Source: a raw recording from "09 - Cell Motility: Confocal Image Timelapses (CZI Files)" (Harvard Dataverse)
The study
Live cells with a constitutive red reporter were imaged hourly in hydrogels (3D culture inferred) in three conditions: Control, Stiff and CondMed (inferred: untreated, stiffened gel, conditioned medium). Each had three gels and three fields per gel, over four sessions. Species, cell type, gel composition, and treatment timing and dose are not stated.

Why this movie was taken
It is one recording of the set made for cell tracking: Stiff, gel 3, field 1, last session. Left (grey): red reporter, maximum projection of 27 confocal planes (nominal step 5.67 µm). Right: the same signal in red over brightfield (middle plane only), which the authors used to track gel drift. 10x/0.30; field 639 µm, 1.07 µm per pixel. Ten frames, 1 h apart, labelled hours 65-74 (file clocks suggest up to 1 h earlier; hour 0 undefined). Fluorescence is lightly smoothed and its brightest parts saturate; contrast is fixed within the movie. The projection hides depth. Drift is uncorrected, so motion shared by the whole field is gel or stage drift. Cells can brighten or fade by moving in depth; lack of red does not mean lack of reporter.

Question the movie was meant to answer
What, if anything, do individual cells do in position and shape over these 9 h, apart from motion shared by the whole field?

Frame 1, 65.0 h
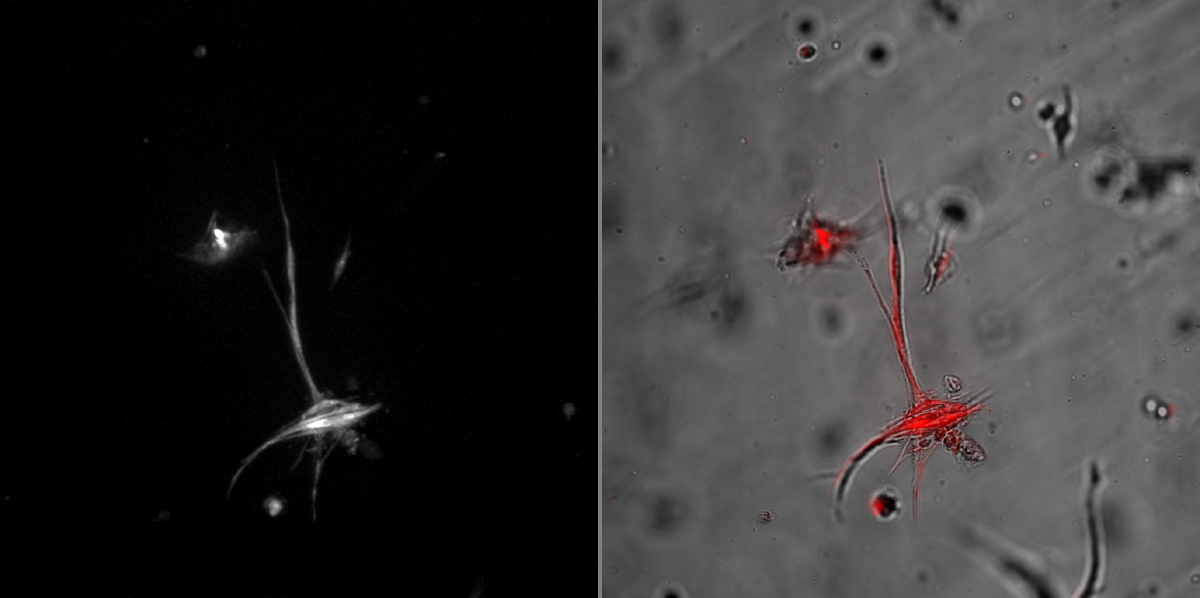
These are living cells carrying a constitutive red reporter, probably embedded in a stiffened hydrogel. The reporter reveals where cell material lies, not adhesion or force. In other 3D matrices, elongated cells push out actin- and microtubule-supported processes, grip the network through integrins and pull with actomyosin. Advancing the cell body usually also requires pores wide enough to pass through, or proteolysis to open them; a stiff, tight network can permit long processes yet hold the body back. The hourly series asks whether cells extend, retract or relocate relative to their neighbours.

At 65 h, some cells are already well spread. The largest labelled structure sends a process roughly 250 µm long from a bright, streaked centre, with a thinner branch toward a neighbouring irregular cell, a curved arm on another side and several fine protrusions. Its parallel strands could belong to one large cell or several overlapping spindle cells; the projection cannot separate them. Granular rounded bodies beside it may be blebs, debris or dying cells. Nearby, a small spindle cell and a compact rounded one show that spreading is uneven, and elongated cells without evident red also occupy the gel. One frame cannot distinguish active extension from a stable, anchored shape.

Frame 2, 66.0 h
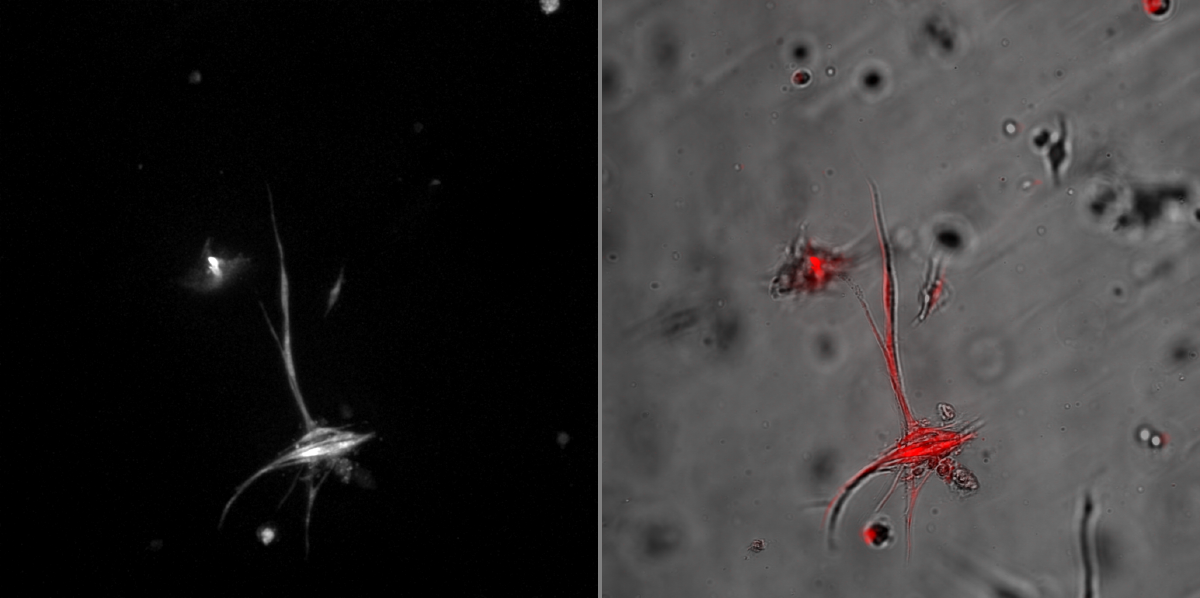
The cells hold their bodies in place over this hour while two process ends of the large cell or cluster begin to change. The whole field shifts by roughly 30 µm, carrying red cells, unlabelled cells and rounded debris together, so this is gel or stage drift and not migration; the reporter-bright cell newly present at the edge was carried into view. Once that shift is removed, the streaked centre and curved arm keep their form. The thinner branch ends roughly 6-10 µm nearer its base, although its remaining shaft is no dimmer, so fading does not explain the loss. The long process's thin tip reaches perhaps 5 µm further in brightfield, bending toward a faint thread that already lay beyond it at 65 h.

One process may therefore be probing outward while its sister gives way, as expected if each end makes and releases its own attachments, but one interval cannot separate this from tilt in depth. The thread ahead of the long process could be a matrix track or a remnant of earlier, longer reach. The small spindle and the compact rounded cell keep their general form. The irregular neighbour's faint skirt looks slightly dimmer, but a change in depth could explain that. The stiff matrix may be holding the cell bodies, but this movie alone cannot show that.

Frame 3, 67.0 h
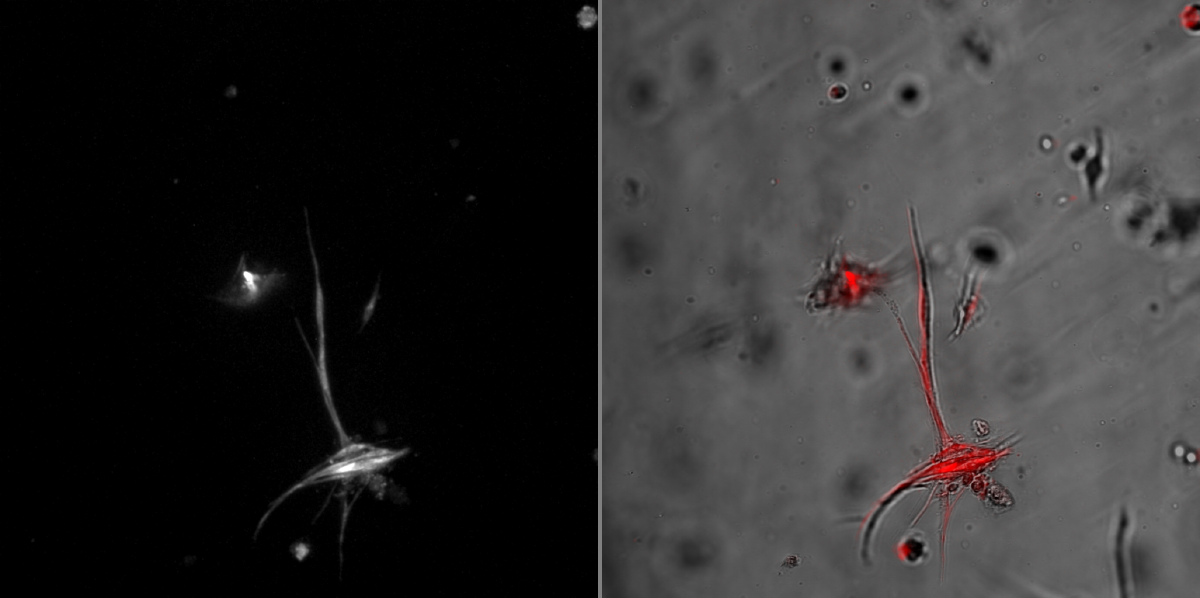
The long process probably begins to withdraw at its far end, while the cell bodies stay anchored relative to one another. The whole gel or stage shifts by about 40 µm, a displacement shared by the large cell or cluster, its irregular neighbour, the compact rounded cells and the unlabelled elongated cells, so no body has clearly migrated. With that removed, the long process's tip lies roughly 10 µm nearer its base in both the reporter and brightfield, so fading of the reporter alone is unlikely. A thin strand stays where the tip was, as if the end drew back and left some attachments behind. This reverses the slight forward reach of the previous hour; adhesions at the tip may be releasing under actomyosin tension, though neither is labelled, and tilt in depth remains possible from one step.

The change is local. The streaked centre, thinner branch, curved arm and fine protrusions keep their arrangement, which strengthens the case for a stably attached body. The small spindle's upper tip looks slightly longer, but it is too faint to call growth. The irregular neighbour's faint skirt remains visible, so its earlier dimming does not look like a sustained withdrawal.

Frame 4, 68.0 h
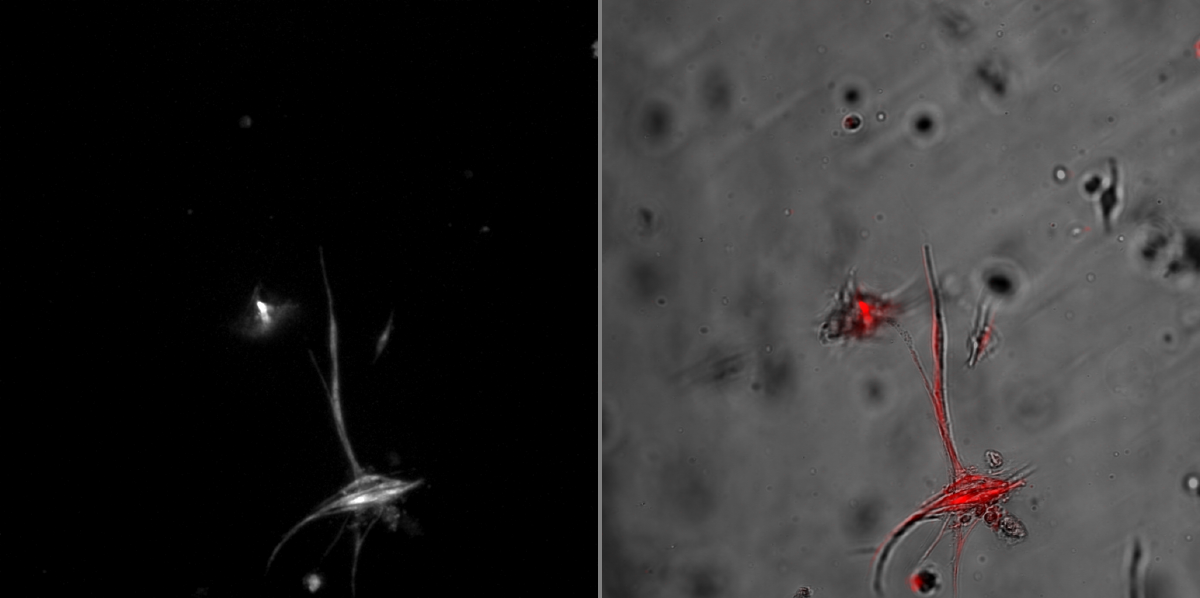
The long process is now probably retracting at its far end. Once the shared gel or stage drift of about 35 µm is removed, its tip lies roughly another 10 µm nearer the base, in the same direction as last hour. The process outline in brightfield shortens along with the reporter, so simple fading is a less likely cause, although tilting out of the plane could still contribute. A faint thread seems to continue past the tip, perhaps a retraction fibre left on gel attachments. Adhesions at the tip may be releasing while actomyosin pulls the end inward, but no marker here shows either.

The withdrawal stays local: the streaked centre, curved arm and compact rounded cell hold their relative positions, and the thinner branch is nearly unchanged, so the cell body is not being pulled forward. The small spindle's upper tip is no longer longer, so the extension suggested at 67 h was not sustained.

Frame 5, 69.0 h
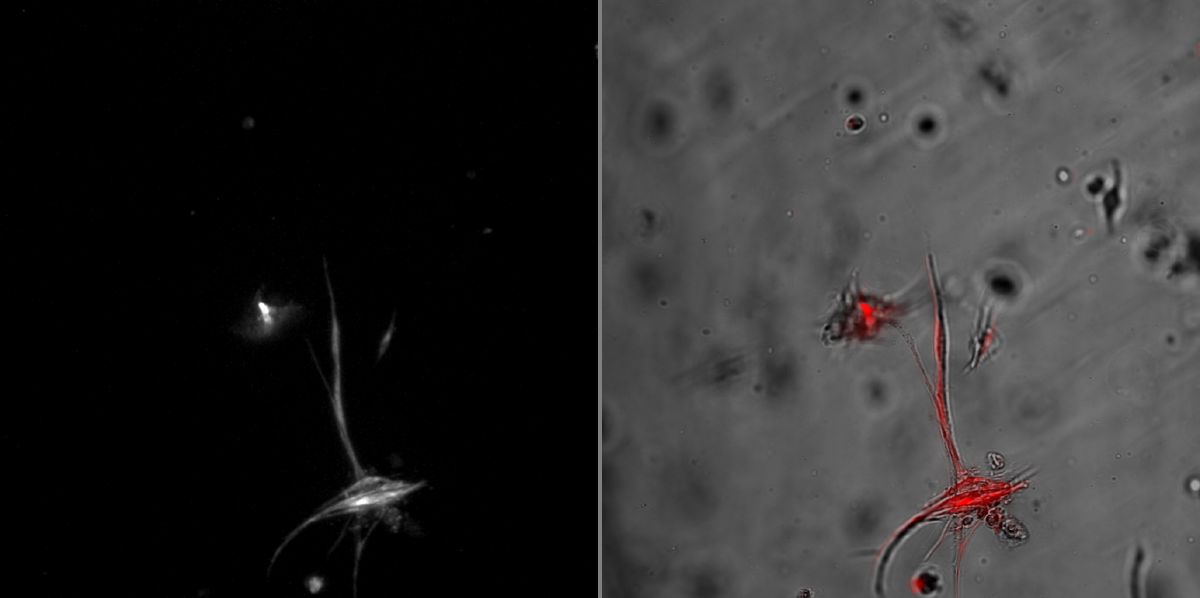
The long process keeps retracting from its far end. The shared drift is now only about 3 µm, yet the tip moves roughly 8 µm nearer the base in both the reporter and brightfield. This third consecutive inward step, about 10 µm/h, strengthens the case for sustained withdrawal over flicker, although a gradual tilt in depth could still contribute. The process's root and the fork with the thinner branch barely move, so the loss is mostly at the far end. Adhesions there are probably letting go as actomyosin and cytoskeletal disassembly draw material inward. A thin thread remains beyond the tip, consistent with a retraction fibre.

The thinner branch's reporter can be followed perhaps 10-15 µm further toward the irregular neighbour, but faintly. Brightfield already showed a thread there, so this could be cell material entering an existing process or a change in depth, and not new outgrowth. The large cell or cluster's centre, the neighbour and the small spindle do not relocate: the cells are remodelling processes without migrating.

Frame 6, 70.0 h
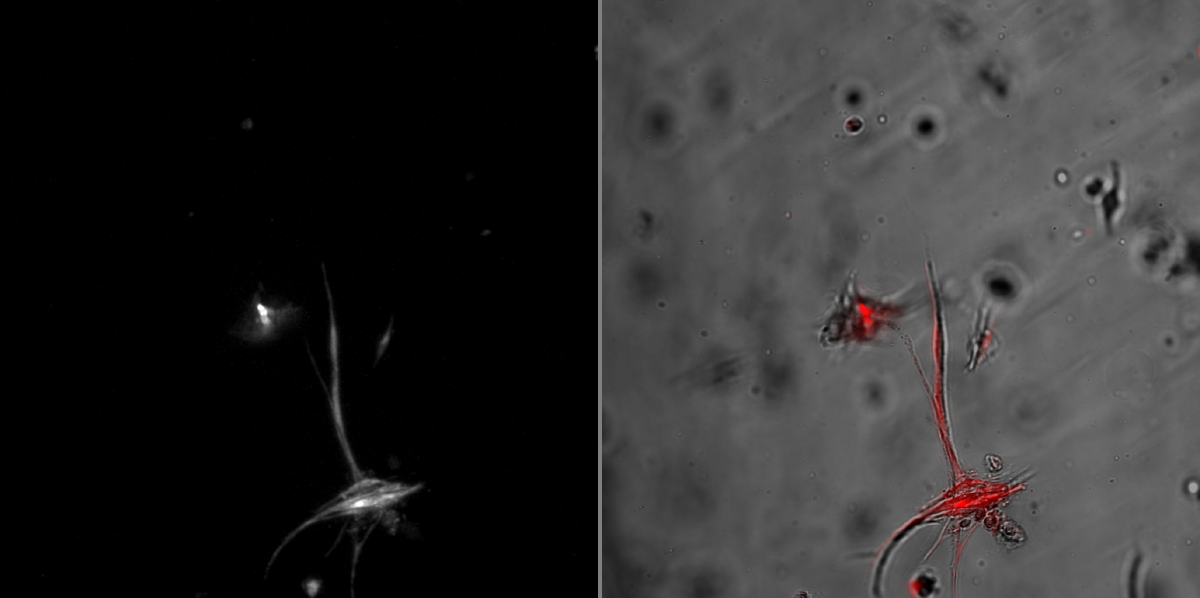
The long process probably keeps retracting, but more slowly. After removing about 2 µm of shared drift, its tip lies only some 5 µm nearer the base, roughly half the recent hourly step. That is close to the uncertainty of locating a faint tip, but the direction is unchanged and the brightfield outline agrees. The root stays put and the shaft remains smooth and taut, not slack or beaded, so this looks like gradual withdrawal under tension and not sudden detachment or breakdown. The cell may be reaching firmer attachments or releasing the remaining ones more slowly; one smaller step cannot establish either.

The thinner branch gains no further length toward the irregular neighbour, so the faint reporter extension at 69 h does not develop into sustained outgrowth. The streaked centre, curved arm, neighbour and small spindle hold their relative positions and forms. The retraction therefore remains local and still does not haul the cell body forward.

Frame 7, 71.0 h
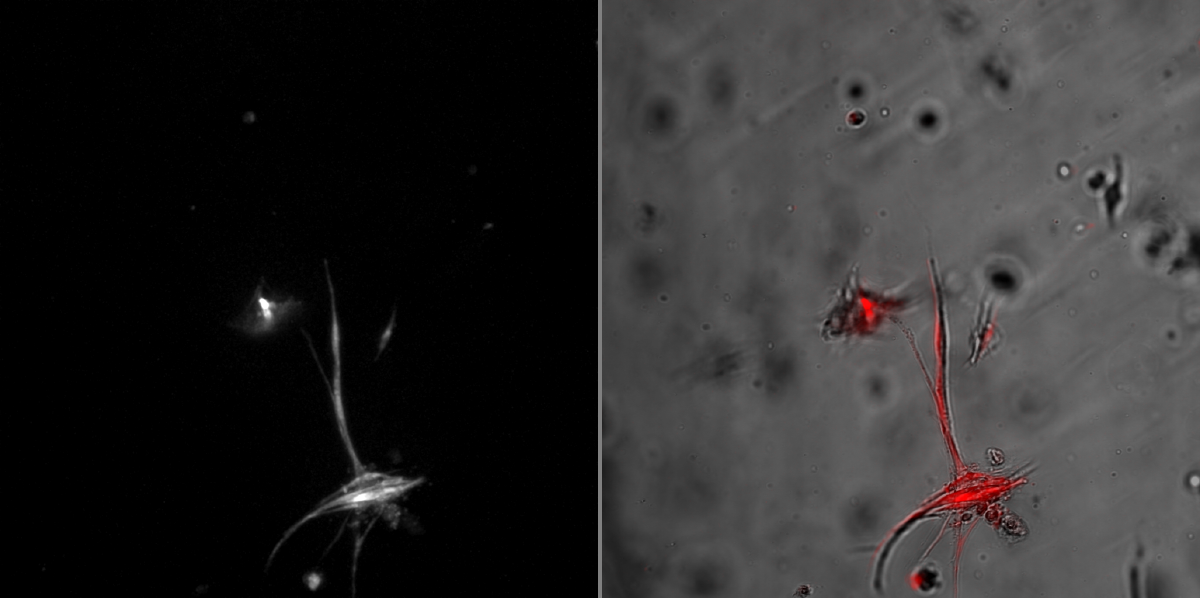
The long process is still probably shortening, but only just. After removing about 7 µm of shared drift, its tip lies roughly 3-5 µm nearer the base, about the limit of measurement. Two small steps in a row, after three of about 8-10 µm, suggest that withdrawal is slowing. The shaft stays straight and its root is fixed, so the remaining process is probably still anchored and under tension, although this movie shows neither adhesion nor force.

The thinner branch shows reporter perhaps 8 µm further toward the irregular neighbour, with its end bending that way. Every labelled object, debris included, is brighter this hour, so part of this could be easier detection; a gain remains after allowing for that. Because brightfield already showed a thread along this path, cell material filling it, or the branch rising in depth, remains as likely as new outgrowth. Contact with the neighbour is not resolved.

A separate elongated cell at the field edge, without evident red at its visible end, also changes: the last 20 µm or so of its process thins abruptly, leaving a small swelling beyond a narrow stretch. Nearby particles stay in focus, so this is probably local withdrawal or pinching in a second cell. The streaked centre, curved arm, neighbour and small spindle do not migrate.

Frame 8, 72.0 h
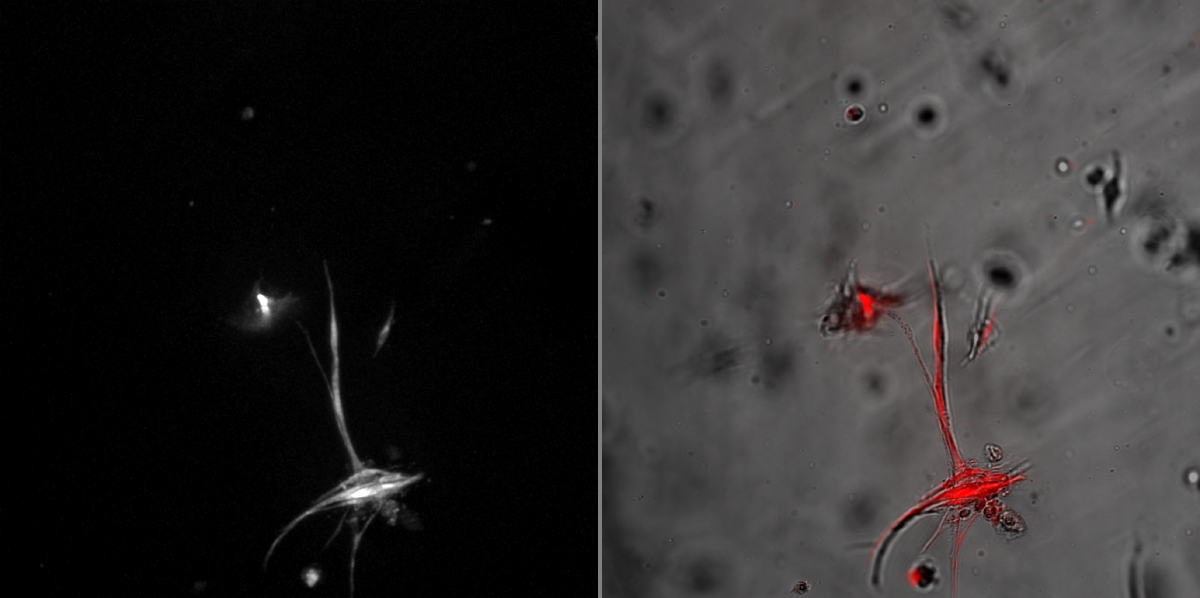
The long process keeps withdrawing at the slower pace. Against about 5 µm of shared drift, its tip lies roughly 4-5 µm nearer the base, a third small step in the same direction. Retraction has therefore slowed since 69 h but not stopped. The thin brightfield thread beyond the tip moves only with the drift, so cell material appears to be drawing back along a fixed strand. That fits a retraction fibre still held by the gel, although depth tilt remains possible. The root and shaft stay in place.

The thinner branch shows reporter perhaps another 5 µm toward the irregular neighbour, following the thread already present. Two successive gains make slow filling of this process somewhat more likely than flicker, but contact is still unresolved. Shortening of one process while its sister holds or gains suggests that each end is regulated locally and the cell is not contracting as a whole.

The streaked centre, neighbour and small spindle do not migrate.

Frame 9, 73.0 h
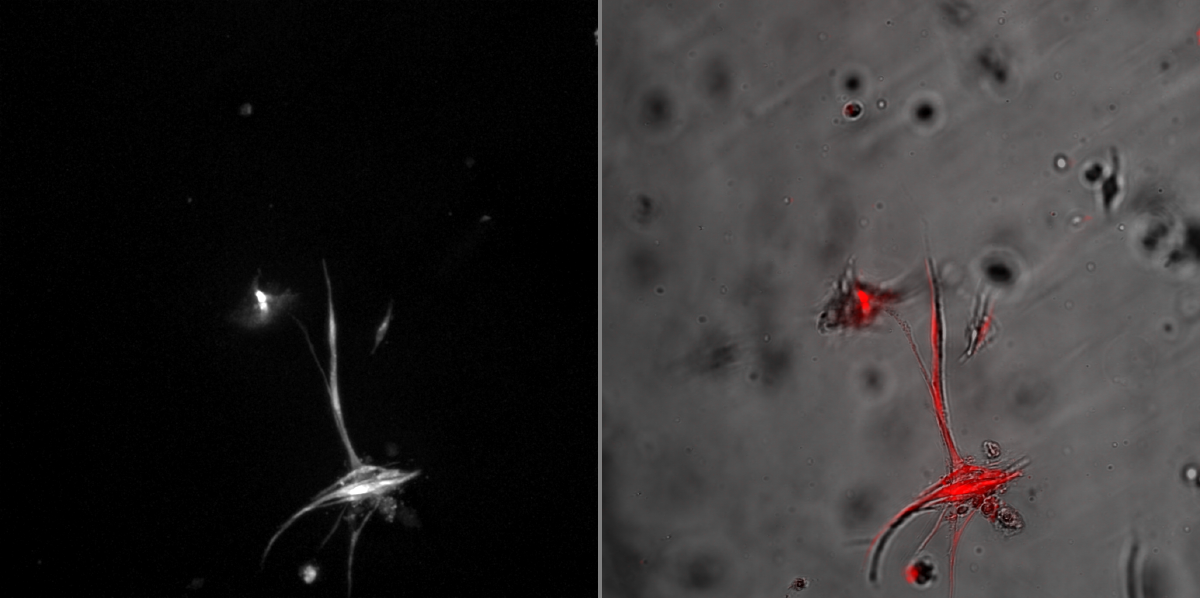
The large cell or cluster shows little further change at its two process ends, and its body stays put. Against about 4-5 µm of shared drift, the long process's tip lies perhaps 3 µm nearer its base in the reporter and barely 1 µm in brightfield. That step is within measurement error; it is the fourth small one in the same direction, so withdrawal is either very slow or stopping. The brightfield thread beyond the tip again follows only the drift, as a fixed strand would.

In the thinner branch, the reporter reaches roughly another 3 µm toward the irregular neighbour, to the border of its faint skirt, where the neighbour's own glow hides the exact end. After two larger gains this favours a real advance over flicker, probably cell material moving into the existing thread, although a change in depth is not excluded. Overlap in projection cannot show contact.

The neighbour's short upper spike looks a little brighter, which depth alone could explain. The streaked centre, curved arm and small spindle do not relocate.

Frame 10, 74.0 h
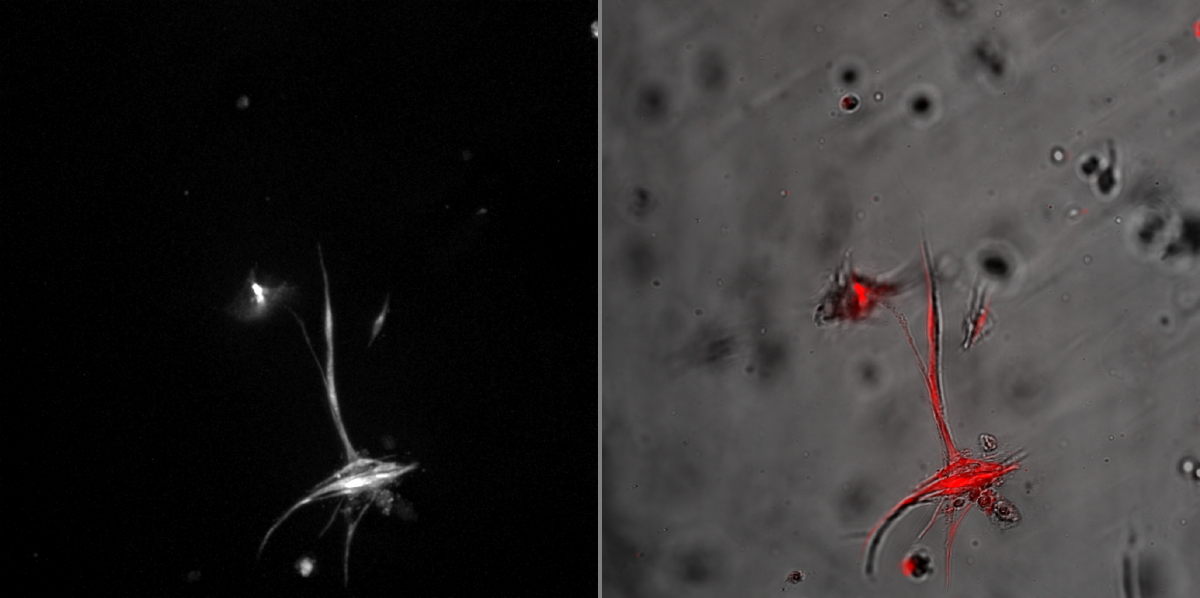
An elongated cell without evident red, far from the large one, abruptly loses one of its two processes. About 20 µm of process seen at 73 h is gone, and that end of the cell is now smooth and rounded, while the opposite process persists. Rounded bodies touching it and particles around it look unchanged, so refocusing is an unlikely cause. One end probably released and was drawn into the body by actomyosin tension; the body itself has moved by no more than a micrometre or so. Rounding before division or death is possible, but the remaining process gives no sign of it yet.

The large cell's long process instead stops withdrawing and appears to push back out. Against about 8-9 µm of shared drift, its tip lies roughly 8-9 µm further from the base in both the reporter and brightfield. The root and the thread beyond the tip stay fixed, so cell material has probably re-entered the strand, perhaps by renewed actin assembly along surviving attachments. Tilt in depth could also do this, and one interval cannot establish regrowth. The process remains some 30-35 µm shorter than at 66 h.

The thinner branch gains no clear length, though its outer shaft carries more reporter; contact is unresolved. Over these 9 h, cells remodel process ends without clearly relocating their bodies.

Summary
Cells probably held in a stiffened gel kept their bodies in place from 65 to 74 h while several remodelled their process ends. The largest reporter-bright cell or overlapping group changed most steadily. Its long process reached slightly further at 66 h, then probably withdrew by roughly 8-10 µm/h until 69 h and by about 3-5 µm/h until 73 h, and appeared to extend 8-9 µm in the last hour. A thin strand stayed in place beyond its tip, so material probably drew back along an anchored strand and later re-entered it. In other systems, adhesion turnover, actomyosin contraction and actin assembly drive such changes; none was labelled here.

A sister branch did the reverse: its reporter drew back roughly 10 µm by 68 h, regained about 15 µm at 69 h, then advanced about another 15 µm toward the irregular neighbour between 70 and 73 h along an existing thread before pausing. Opposite behaviour on adjacent processes suggests local control. Between 73 and 74 h, a distant elongated cell without evident red lost a process about 20 µm long. The streaked centre, curved arm, small spindle and compact rounded cell largely kept their forms.

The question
This movie answers partly. Individual cells do not clearly migrate: bodies hold their arrangement to within a few micrometres once the shared motion is removed. That motion includes a slight rotation of about 1° and a little gel deformation as well as a shift, so small differences in drift between distant cells are not migration. Cell shape does change locally. The long process shortens between 66 and 73 h, and at 74 h it remains about 30 µm shorter than at the start. Its changes appear in brightfield too, so they are not brightness effects. The reporter signal of all objects dips toward 70 h and recovers, as it does in other movies of the session, so part of the branch's apparent gain after 70 h may be easier detection; at 73 h it still reaches well past its 65 h end. Movement in depth, slow migration and changes faster than an hour remain unresolved. Bodies also stayed put in one control field checked, so their immobility cannot be credited to stiffness.

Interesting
1. The long process may retract and regrow along a retained strand. Repeated inward steps in reporter and brightfield make retraction likely; the single outward step at 74 h leaves regrowth uncertain. Part of the strand already lay beyond the tip at 65 h, so it could be a matrix track or a remnant of earlier reach. Imaging every few minutes in full 3D with membrane, actin and adhesion markers, with and without myosin inhibition, would test it.

2. The thinner branch fills toward the irregular neighbour along a beaded thread, which could be an intercellular bridge, a retraction fibre or a shared track. The advance is moderately certain, but contact is unknown. Differently labelled membranes and higher-resolution stacks would show whether the cells join; photobleaching or photoactivation would test exchange.

3. The elongated cell without evident reporter lost one process within the last hour and rounded at that end, while its other process and the objects beside it looked unchanged. Loss of the process is fairly certain, since refocusing would have altered its surroundings; whether it is simple release or early rounding before division or death is unknown. Another such cell at the field edge thinned along the end of its process from about 70 h, with less certainty. Longer imaging with brightfield stacks, a nuclear dye and a death marker would distinguish these.

